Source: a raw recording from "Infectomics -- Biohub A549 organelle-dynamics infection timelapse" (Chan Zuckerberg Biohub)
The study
Live A549 human lung adenocarcinoma cells carrying fluorescent reporters are imaged over time by correlative label-free and light-sheet fluorescence microscopy. With this marker the archive holds 45 fields with dengue virus at MOI 5 and 9 uninfected control fields; the collection follows cell organisation over time with and without infection.

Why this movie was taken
It is one dengue field (MOI 5, well B3) among many, not chosen for what it shows, and may be uneventful. Left: fluorescence; green = G3BP1 (cytosolic; gathers in stress granules), magenta = pAL40, a viral infection reporter. From general knowledge, not the record, such sensors are anchored in the endoplasmic reticulum and are designed to enter the nucleus once cut by the viral protease. Right: label-free phase of the same field, one plane. 67 frames, 30 min apart, 5 to 38 h after infection (archive timing); 0.227 µm per pixel. Frame 42 is empty and shown black. Fluorescence is a projection that may miss part of the cells' depth, with gamma 0.7 and fixed contrast; bright parts can saturate. Bleaching, drift and focus are uncorrected.

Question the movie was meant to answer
Do the distributions of G3BP1 and the infection reporter, and the cells' shape, change over these hours, and if so when and in which cells?

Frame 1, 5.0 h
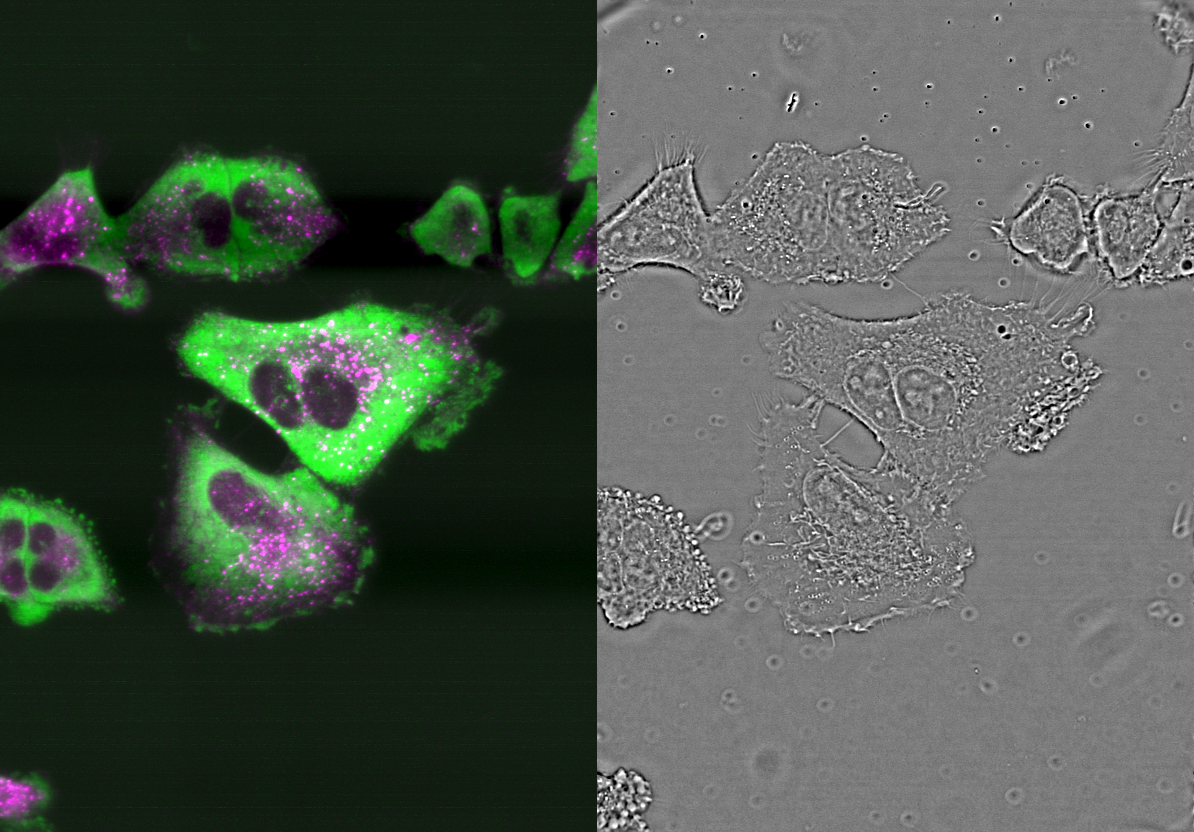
These A549 lung epithelial cells are being watched for the point at which dengue virus takes over their cytoplasm. Dengue's RNA genome is translated and copied at the endoplasmic reticulum, where the viral protease processes the polyprotein; if pAL40 works like similar sensors, that protease should cut it loose and send it into the nucleus. G3BP1 is an RNA-binding protein that normally stays dispersed in the cytosol, but condenses with stalled mRNAs into stress granules when translation initiation is blocked. In other work, flaviviruses often limit this response, so either outcome would be informative.

At 5 h most cells look as expected before viral protein builds up. G3BP1 fills the cytoplasm and is largely excluded from nuclei, with no clear stress granules. The pale dots in the brightest, binucleate cell coincide with pAL40 puncta, so they need not be G3BP1 condensates. pAL40 sits mostly in puncta, many clustered beside nuclei, probably in vesicles or aggregates rather than an even ER network; uninfected control cells carry the same puncta at this time, so they are not a product of infection. Nuclei carry only a faint haze, possibly from overlying cytoplasm; the cell at the upper left has more diffuse signal and is ambiguous. The central cells are well spread, and the rough flap at one edge of the binucleate cell is probably a ruffled lamellipodium.

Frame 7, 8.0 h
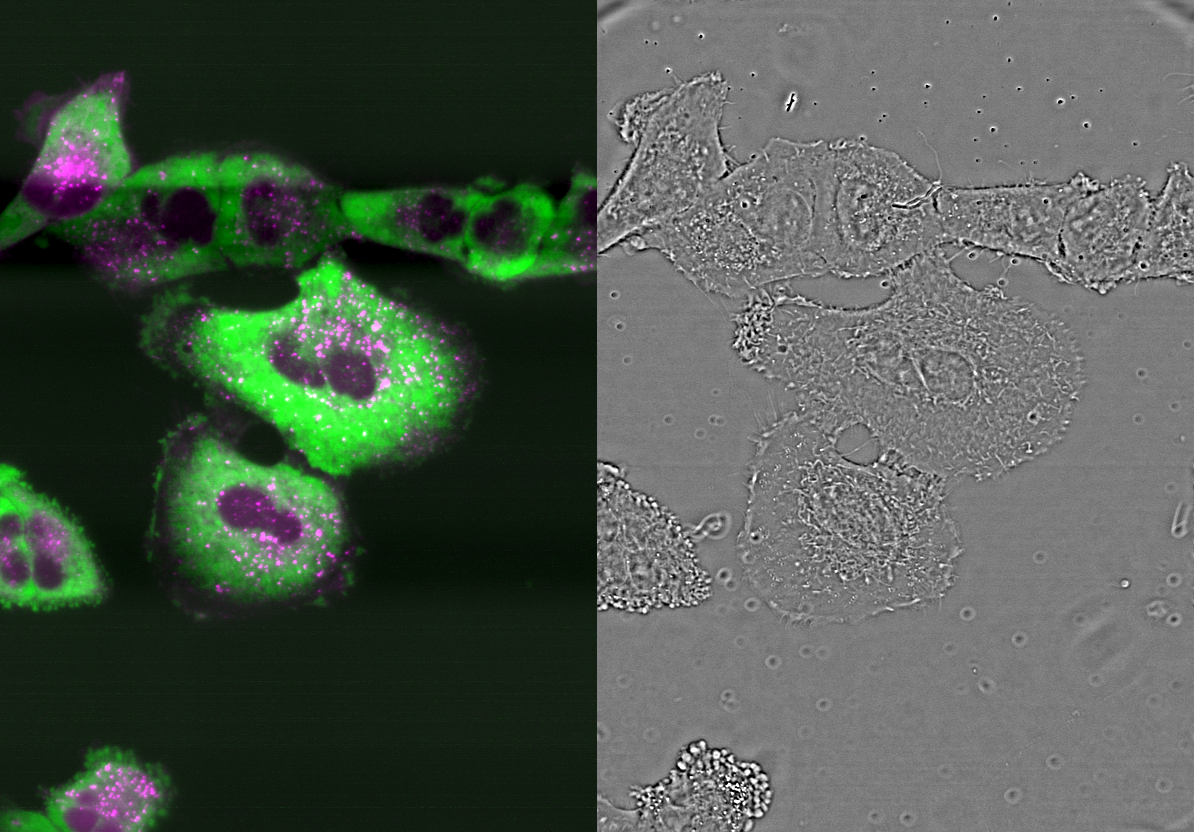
Over these three hours the cells remain active and motile, with no clear sign that viral protease or a translation block has taken hold. The binucleate cell repeatedly forms and withdraws ruffled lamellipodia on different sides, probably through cycles of actin polymerisation and weak adhesion, and pushes an extension toward the pair above; the rough flap it carried at 5 h is gone by 6 h. The small cells on the right elongate and reach that pair by about 6 h, while the upper-left cell sends out a long process that peaks near 7 h and is withdrawn by 8 h.

G3BP1 stays dispersed in the cytoplasm without distinct stress granules. pAL40 remains punctate; in the lower cell its puncta become less clustered as the nucleus shifts and changes shape. That nucleus kept a haze throughout, and the upper-left cell's nucleus is darker than its perinuclear cluster, though uneven illumination limits comparison. Neither shows convincing nuclear entry, but early infection below the reporter's threshold remains possible.

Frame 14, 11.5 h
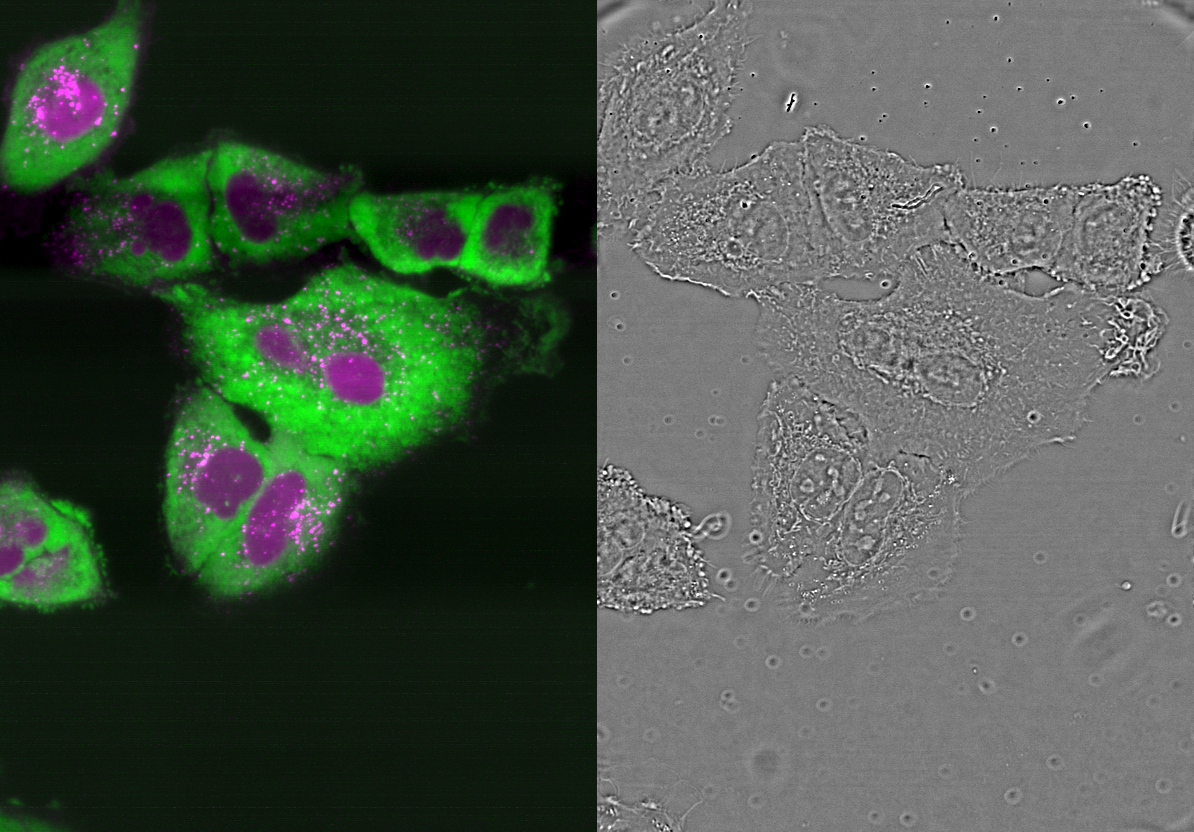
Two things happen here: one cell divides, and pAL40 begins to accumulate in nuclei. By 8.5 h the lower cell has rounded up on retraction fibres, with a dark metaphase-like band between two groups of pAL40 puncta. By 9 h it has split, and its daughters then respread and meet. The puncta gather on either side of the chromosomes and are shared out, as vesicles clustered at spindle poles would be. This cell could therefore still complete mitosis.

In the binucleate cell, which does not divide, nuclear pAL40 climbs from about 9 h and by 11.5 h is roughly three times its 5 to 7.5 h level in the larger nucleus; cytoplasm may partly veil the other. The upper-left cell's nucleus also brightens. The upper pair's left cell and the small cells to its right start later, from about 10 to 11 h, and stay dimmer, but their near-dark nuclei also rise severalfold. This is the first convincing nuclear entry and fits viral protease releasing the reporter: nuclei in uninfected control fields show no such rise, and an ER-anchored dengue reporter in other cells began entering nuclei about 8 h after infection (PMC9640912). The daughters' nuclear signal is harder to read, because reporter could be trapped as nuclear envelopes reform. G3BP1 stays dispersed, so any early viral translation has provoked no visible stress granules.

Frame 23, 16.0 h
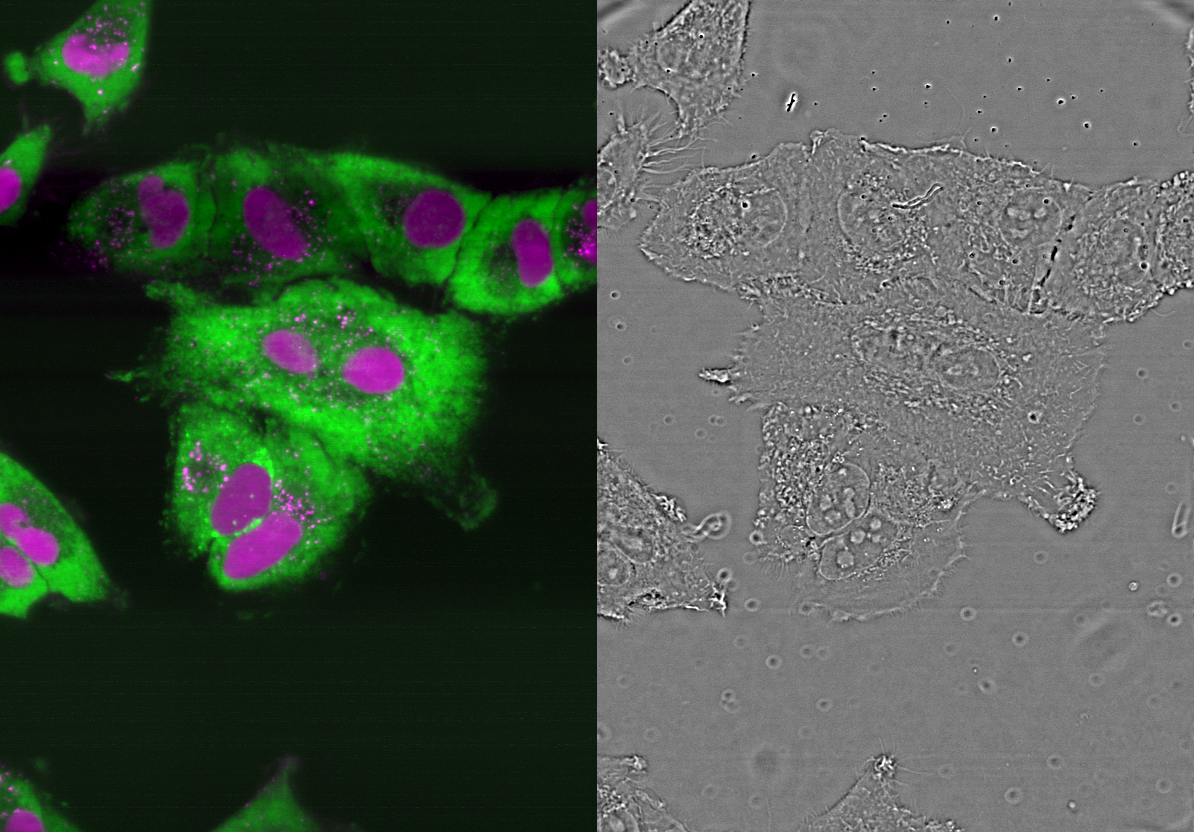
Viral protease activity now appears widespread: nuclear pAL40 rises gradually in almost every cell in view. Both nuclei of the binucleate cell are now clearly labelled, and the upper pair and their right-hand neighbours, weak at 11.5 h, at least double without dividing, so mitotic trapping cannot explain the rise there. Near-universal infection is plausible at MOI 5. Slow leakage or reporter build-up alone is unlikely, because in uninfected control fields nuclei stay no brighter than the cytoplasm around them. Cytoplasmic puncta become sparser or dimmer in the binucleate cell but persist; puncta also thin out in uninfected cells, so their loss does not by itself report cutting.

The upper-left cell, already labelled, rounds up by 13 h, when its signal looks mixed throughout, as expected once the nuclear envelope opens. By 13.5 h two cells, probably its daughters, lie apart with strongly labelled nuclei, which suggests rapid re-import of soluble reporter. Infection, if present, has therefore not blocked division here. The cells keep ruffling and the upper row closes into a continuous chain, while G3BP1 stays dispersed without clear stress granules.

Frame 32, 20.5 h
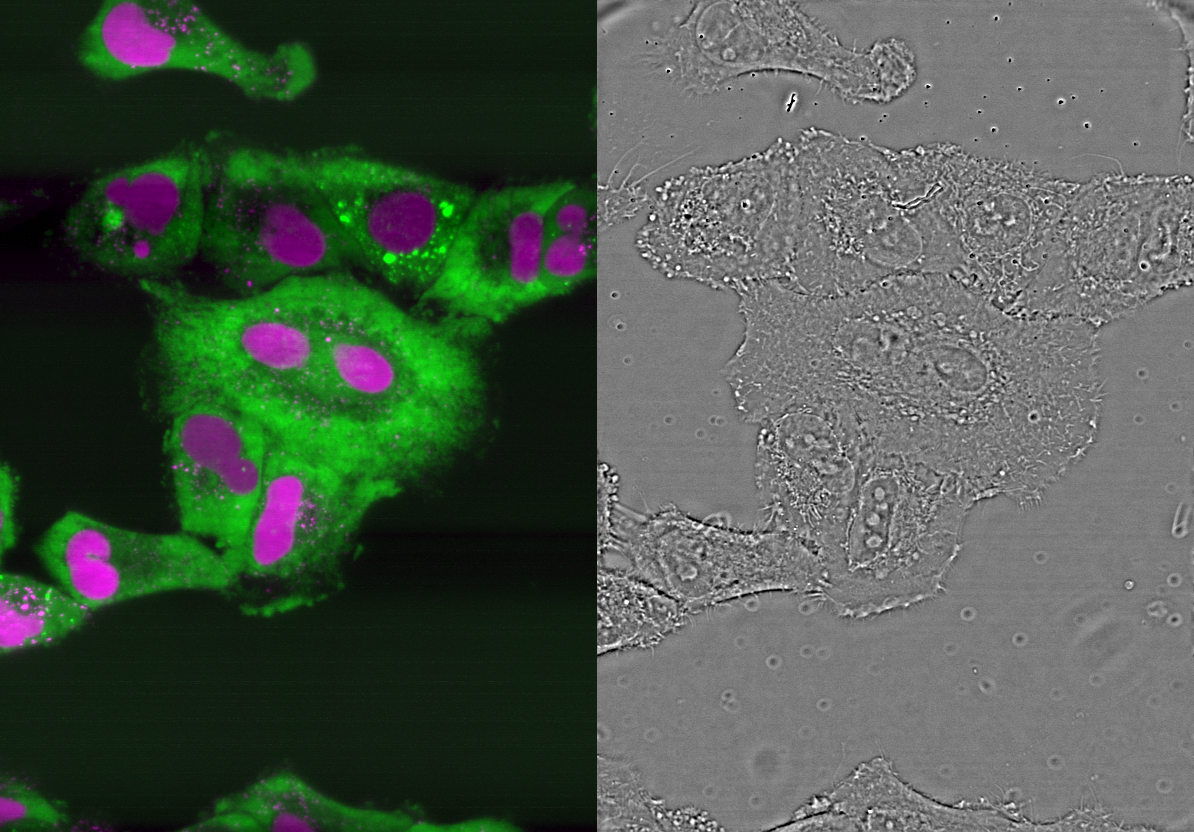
G3BP1 now condenses, but only in some cells. In the third cell of the upper row, one of the small cells that closed up beside the original pair, G3BP1 is dispersed at 16.5 h and granular by 17 h; the granules coarsen and persist to 20.5 h, while the surrounding cytoplasm looks dimmer. The left-end cell of that row, a member of the pair, shows small granules by 17.5 to 18 h, then one clump beside its nucleus from 18.5 h, probably by fusion or gathering. A strongly labelled cell that moves into the left cluster also carries G3BP1 granules by 19.5 h. These resemble stress granules, perhaps because viral double-stranded RNA activates PKR and stalls translation initiation, though no marker here tests that, and in other human cells dengue suppressed both stress granules and eIF2α phosphorylation (PMC5225315). The binucleate cell and lower daughters have strongly labelled nuclei yet keep G3BP1 dispersed, so reporter entry alone does not predict the response; viral suppression or differing viral load could explain this.

Nuclear pAL40 in the binucleate cell peaks near 18 h. One daughter's nucleus becomes dumbbell-shaped by 19 h, and the left-end cell shows a satellite pAL40 body, probably a micronucleus, since a similar G3BP1-free body lay beside this nucleus at 8.5 to 13.5 h. Lobed nuclei are common in uninfected fields too, so infection need not cause them. All these cells stay attached.

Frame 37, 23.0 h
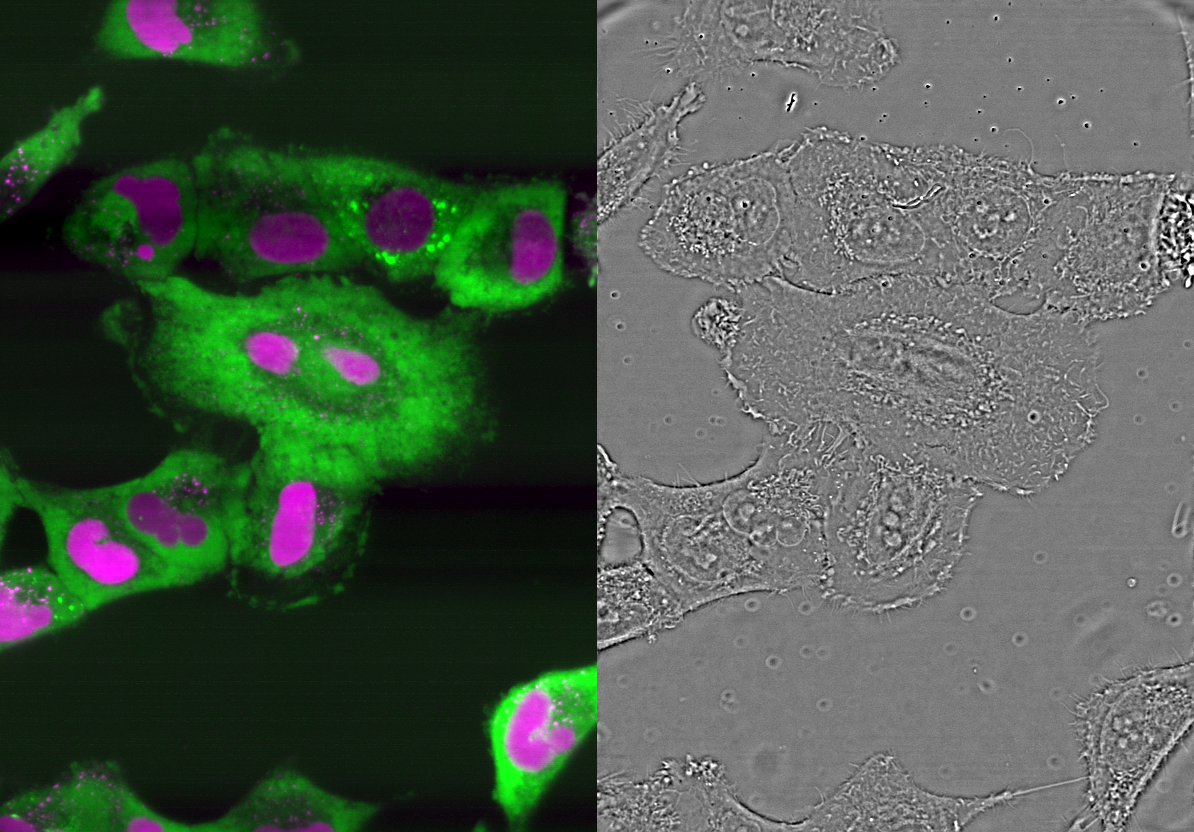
Infected cells now diverge further, and one is probably dying. At the right end of the upper row, the cell with the lobed nucleus separates by 21.5 h and becomes a dense, granular body, with only faint signal left at 23 h and no recognisable nucleus. This looks like death, but it sits at the field edge and may be only rounded or out of the projection.

Stress granules persist in the third cell of the upper row but are smaller by 23 h, perhaps as translation partly recovers, and a strongly labelled cell in the left cluster keeps its own granules. The left-end cell's clump loosens into a mottled patch in a nuclear indentation, so my earlier stress-granule reading is less secure; it could be cytoplasm between crowded perinuclear membranes.

In the binucleate cell both nuclei shrink, from about 125 and 110 µm² in projection at 20.5 h to 85 and 70 µm² at 23 h, and one tapers within a ring of granular organelles, while G3BP1 stays dispersed. One lower daughter leaves its sister and joins the cell to the left, its nucleus becoming more lobed, and another strongly labelled cell with a lobed nucleus migrates in from below: nuclear reporter is compatible with motility.

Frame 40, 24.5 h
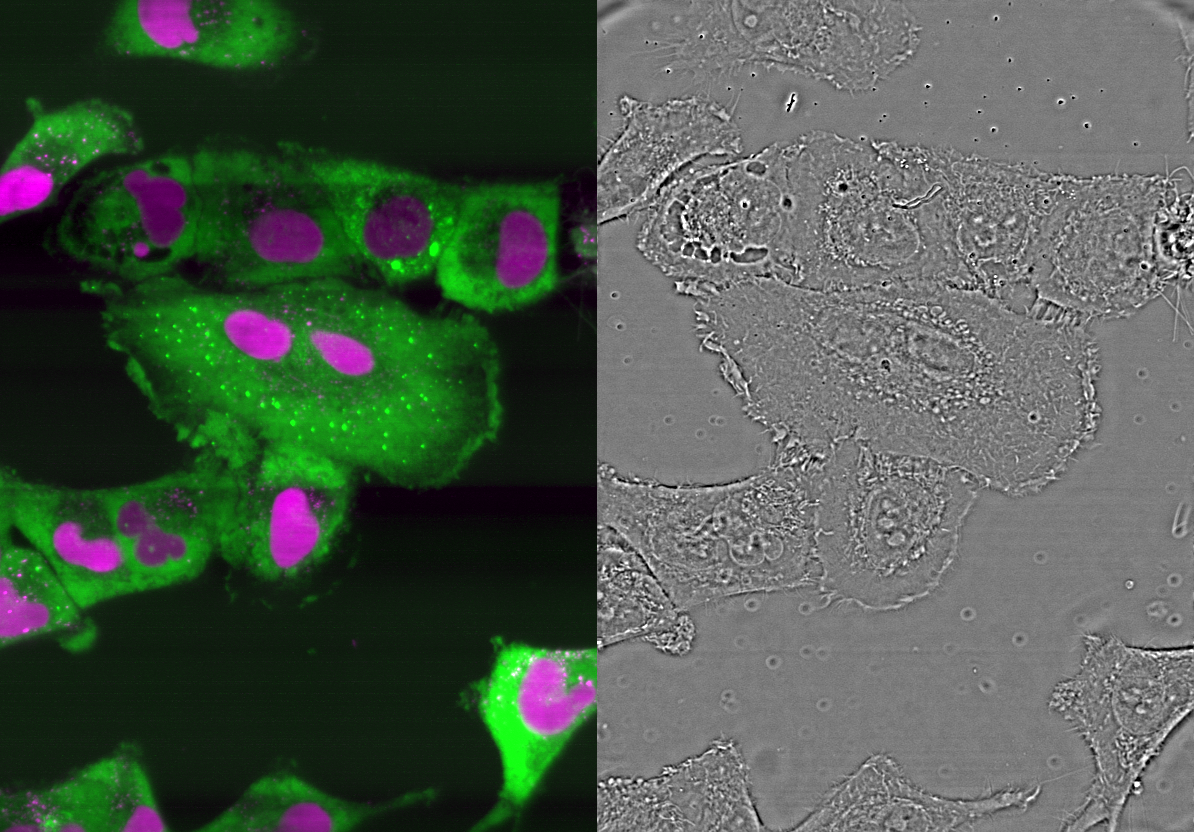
The binucleate cell abruptly mounts a stress-granule response. Its G3BP1 is still dispersed at 24.0 h, but by 24.5 h dozens of small condensates dot the whole cytoplasm while the signal between them looks smoother and dimmer. Such a fast, cell-wide switch fits a threshold: once translation initiation stalls, released mRNAs drive G3BP1 to condense. PKR sensing of viral RNA is a plausible trigger, but untested here. The response comes some 15 h after nuclear pAL40 began rising, and the touching lower daughter shows no comparable burst, so the timing is set within each cell. Both nuclei are fuller again, so the shrinkage I noted at 23 h was not a lasting collapse.

In the third cell of the upper row, granules become fewer and larger beneath the nucleus, probably by fusion with some dissolving.

The left-end cell suddenly gains G3BP1-free vacuoles around its margin, perhaps macropinosomes or swollen endosomes or ER; whether this is injury remains open. In the daughter that moved to the left cluster, which still has dispersed G3BP1, the nucleus becomes three-lobed.

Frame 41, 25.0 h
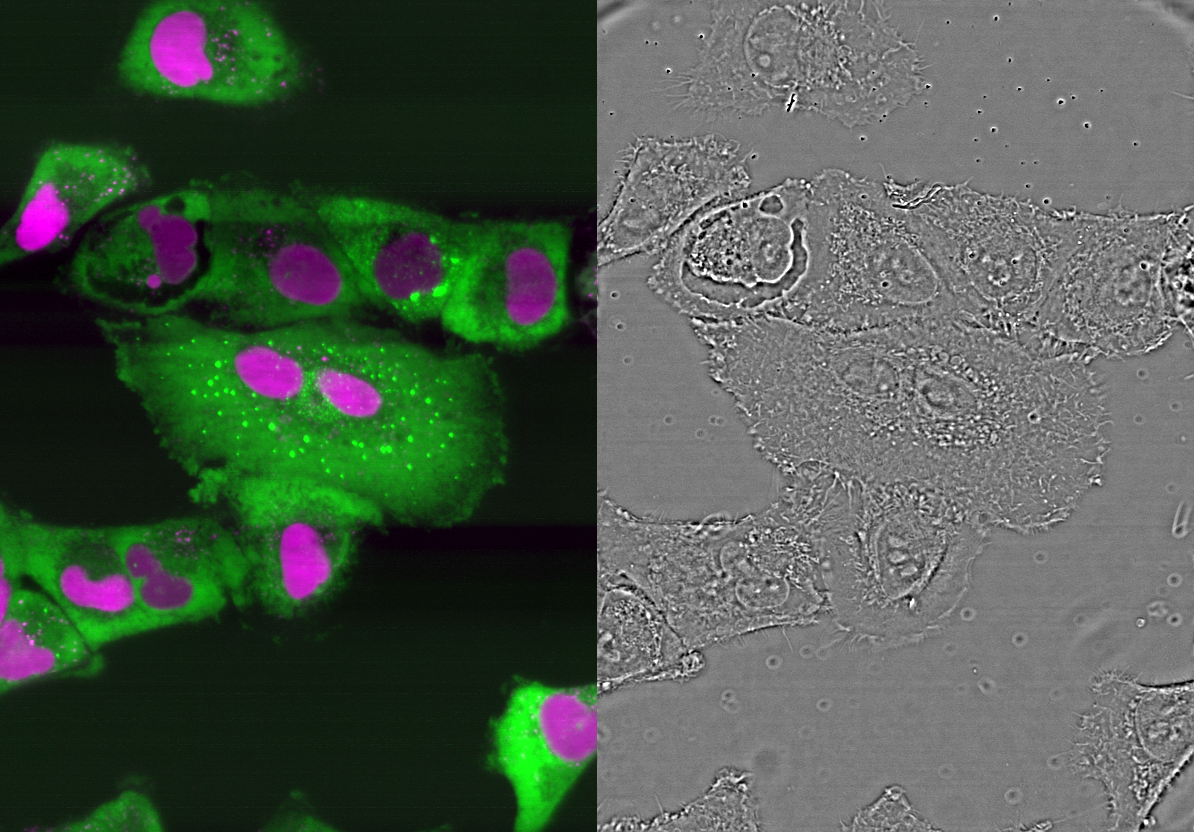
The left-end cell's vacuoles coalesce within half an hour. The separate G3BP1-free pockets become one crescent-shaped space that wraps the lobed nucleus and mottled perinuclear cytoplasm, leaving a thin outer rim that still holds G3BP1. Phase shows the same sharp boundary, so this is probably a real compartment filling with fluid, perhaps fused macropinosomes or swollen ER. An enclosed cell inside a neighbour (entosis) could look similar, and no membrane marker separates these. The nucleus keeps its pAL40 and the rim remains intact, so the cell has not obviously lysed.

In the binucleate cell the stress granules persist, so the switch at 24.5 h was not a brief flicker. Some are larger and the outer lamella holds fewer, which fits fusion and inward transport, while fine G3BP1 specks now gather between and around the nuclei, perhaps by microtubule-based movement. The touching lower daughter pushes a broad ruffle against this cell but keeps its G3BP1 dispersed, so the response still does not spread between neighbours.

